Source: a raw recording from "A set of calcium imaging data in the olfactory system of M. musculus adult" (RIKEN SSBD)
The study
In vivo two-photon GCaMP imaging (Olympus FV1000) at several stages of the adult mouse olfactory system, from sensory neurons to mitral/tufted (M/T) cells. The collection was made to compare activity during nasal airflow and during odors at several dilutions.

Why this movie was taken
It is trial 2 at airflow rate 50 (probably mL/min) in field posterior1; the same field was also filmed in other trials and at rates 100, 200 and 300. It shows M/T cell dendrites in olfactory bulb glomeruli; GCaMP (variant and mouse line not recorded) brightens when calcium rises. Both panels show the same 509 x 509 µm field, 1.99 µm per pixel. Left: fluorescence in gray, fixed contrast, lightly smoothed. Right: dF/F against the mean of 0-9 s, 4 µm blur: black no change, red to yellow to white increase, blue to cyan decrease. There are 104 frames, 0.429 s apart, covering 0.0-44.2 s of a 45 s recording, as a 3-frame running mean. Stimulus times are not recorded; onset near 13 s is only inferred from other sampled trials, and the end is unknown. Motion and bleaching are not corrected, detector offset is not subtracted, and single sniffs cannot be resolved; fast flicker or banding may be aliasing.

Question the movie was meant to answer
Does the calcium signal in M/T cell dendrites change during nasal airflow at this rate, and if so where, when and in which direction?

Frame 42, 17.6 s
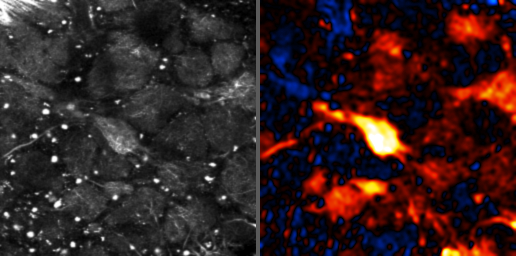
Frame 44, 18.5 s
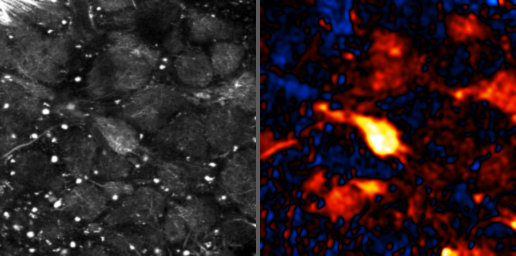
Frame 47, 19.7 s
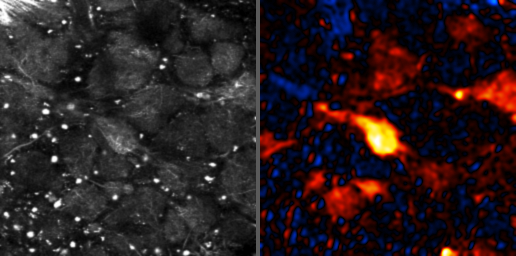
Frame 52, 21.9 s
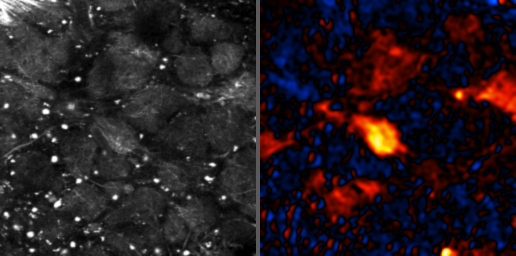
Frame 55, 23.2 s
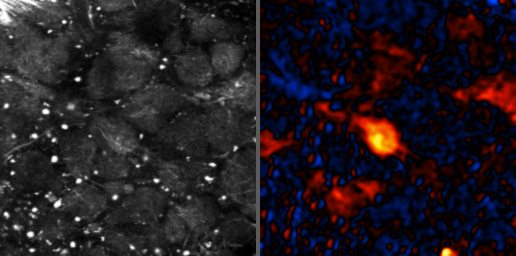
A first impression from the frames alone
A second compact source outlasts the main response and re-brightens together with the delayed spot. Seen in frames: as the lower-right tuft empties by 17.6-18.5 s, a small source at the bottom margin stays near display saturation. It is still high at 24.5-26.2 s, shrinks at 27.0-27.5 s and is gone by 28.8 s. It is faintly up again at 33.9 s and clearer at 35.2 s, when the compact spot beside the right-hand tuft has its second bout, and is absent at 36.5 s. The notes do not mention it. Inference: two distant small sources that are both active late and both return near 34-35 s could be one class of juxtaglomerular cell, or neurites, with delayed drive and shared later input. A fixed displacement does not explain the loss at 28.8 s and the return, because the paired signals at other spots persist. Weakness: it is cut by the field edge, where small motion or focus changes matter most, and its decay is longer than that of the other spot.

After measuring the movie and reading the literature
One small spot answers airflow two seconds late
In one field of a mouse olfactory bulb, a roughly cell-sized spot at the edge of the picture lights up about two seconds after most of the field responds to nasal air and stays lit for about 10 to 15 seconds in all six recordings checked, but the proposed link to a second spot does not hold up in the repeats.

The repeats count against the proposed partnership. The first reader saw a small source at the bottom margin outlast the main airflow response and brighten again near 34-35 s with a compact spot beside the right-hand tuft, and suggested one class of cell with delayed drive and shared later input. The joint return is clear in this movie, weak in 50_3 and absent in the other four. Same-trial correlations range from -0.43 to 0.87, and shuffling trials gives equally high values (p = 0.44). In 100_1 the right-hand spot has a 91% bout at 32 s alone. It also starts with the field, so it is not delayed in the same sense. Against this, the overlap within this one movie is tight, so an occasional link cannot be excluded.

The source itself is real. It is a roughly 10 µm profile a few pixels inside the frame, seen in both panels. It peaks at 131% or more, falls to 17% by 28.8 s and returns to 34% at 34.7 s. Deposits near the same edge reach up to 24% during the main response but stay between -12 and +14% from 17 to 26.5 s. Lateral motion is too small to explain it; axial motion was not measured.

What the reader did not state is that this source starts late. Its half-rise follows the field's by 1.9-2.3 s in 6 of 6 movies. Neither the running mean nor the scan time can create that delay, though the running mean could merge bursts into a plateau. It is not the only late element: other small regions half-rise at 15 s or later, but none in more than three of the six movies. It lasts 9.7-10.6 s at half height at rate 50, 11.2 s at 100 and 15.5 s at 200. Only the single 200 trial stands apart; by another threshold one rate-50 trial outlasts the 100 trial.

The cause is untested. Late recruitment of a principal cell fits published mitral latencies of 0.5-2 s for odors (PMC4219419), the nearest paper opened; juxtaglomerular cells usually start within about 150 ms of each other (PMC6397951). Release from a general decline of the field does not fit rate 200, where bottom filaments and the left glomerulus stay active, but the lower-right glomerulus falls near 15.1-15.6 s in every movie, so release by it remains possible. Cell type is unknown, and all six movies show one field, so this is one element.

What is left as new is small: a known kind of late, long response, here to airflow, repeating at three flow rates. The likely source paper could not be read. Shifting the field and taking a z-stack, with flow times recorded, would settle what the spot is.

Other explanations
1. E and S are one class with shared late input: for, the joint event in 50_2 (and about 20% each in 50_3). Against, S starts with the field, the trial shuffle is negative, and S has late bouts alone in 50_4 and 100_1. About 5%.
2. Edge motion or focus change: against, small displacement, deposits near baseline after 17 s, same timing in 6 of 6 movies. Axial movement was not measured directly. Under 3%.
3. Spill-over from the bottom filaments: against, they rise at 13.5 s and at rate 50 half-fall near 17 s, while E rises at 15.5-15.9 s and half-falls at 25-26 s. The deposit signals of up to 24% at 13-17 s show that some spill-over exists early. Under 5%.
4. Release from inhibition: for, E's half-rise follows the fall of the lower-right tuft (15.1-15.6 s in 6 of 6 movies). Against a release by the field in general, at 200 the bottom filaments and left glomerulus stay up to about 23 s and E still starts at the same time. Release by that one glomerulus is not excluded. About 25% as the cause of the delay.
5. Late recruitment of a M/T cell during continuing stimulation: for, published mitral latencies of 0.5-2 s (PMC4219419). Untested here. About 45%.
6. Astrocyte: for, slow onset and long duration. Against, the field is recorded as M/T cells, and 10-80% rise takes only 1.2-1.6 s under a 1.3 s running mean. Mouse line not recorded. About 10%.

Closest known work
PMC4219419 (opened, passages read), the nearest: two-photon imaging of mitral, tufted and glomerular-layer cells; tufted and interneuron latencies usually under 0.5 s, mitral 0.5-2 s or later, slow rise and decay in some, occasional mitral off-responses. Same: a late, long element beside early ones. Differs: odor rather than airflow, identified somata. Left as new: only the airflow stimulus and the repeat of one element's delay over three flow rates.
PMC3578271 (opened, passages read): juxtaglomerular cells with ON, inhibited (12%) and OFF (3%) responses. Differs: E begins well before the field drop at about 23 s that probably marks the end of flow.
PMC6397951 (opened, passages read): juxtaglomerular onsets spread over about 150 ms; E would be an outlier.
PMC6597857 (opened, passages read): a fraction of short-axon cells have prolonged responses; late interneuron onsets are rare. Timescale of a single inhalation.
PMC8059884 (opened, passages read): prolonged and slowly rising glutamate input onto M/T dendrites, driven by odor.
PMC13116878 and PMC12506969 (opened for search words only): airflow-related bulb activity; no matching late element in the passages returned.
PMC6596515 (airflow activity in the bulb): could not be opened.

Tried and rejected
E-S coupling: negative in the trial shuffle (p = 0.44 over six movies), though the overlap within 50_2 alone survives circular shifts. My earlier reading that E is the only late region, taken from a strict four-trial map, was too wide: single-trial maps give other, smaller late spots, and a beaded process near y242, x160 also outlasts its glomerulus in 100_1. My earlier reading of a graded effect of flow on duration: narrowed to the 200 trial. "Deposits stay flat": narrowed, since they reach up to 24% during the main response. Field-wide event at 34-35 s: field mean changes by only about 1%, but a spot near y50, x136 brightens about then in 50_2, 50_3, 50_4 and 100_1. General release from inhibition: not supported at 200; release by the lower-right glomerulus not excluded. Processing: the 3-frame mean blurs timing by about 0.4 s and one scan takes 0.43 s, so neither makes a two-second delay; it can merge repeated bursts into a plateau. The colour ceiling hides the true peak. Averaging over trials does not create the delay, which is present in each trial. Not run: the 300 movie (limit of five), axial motion, cell type.

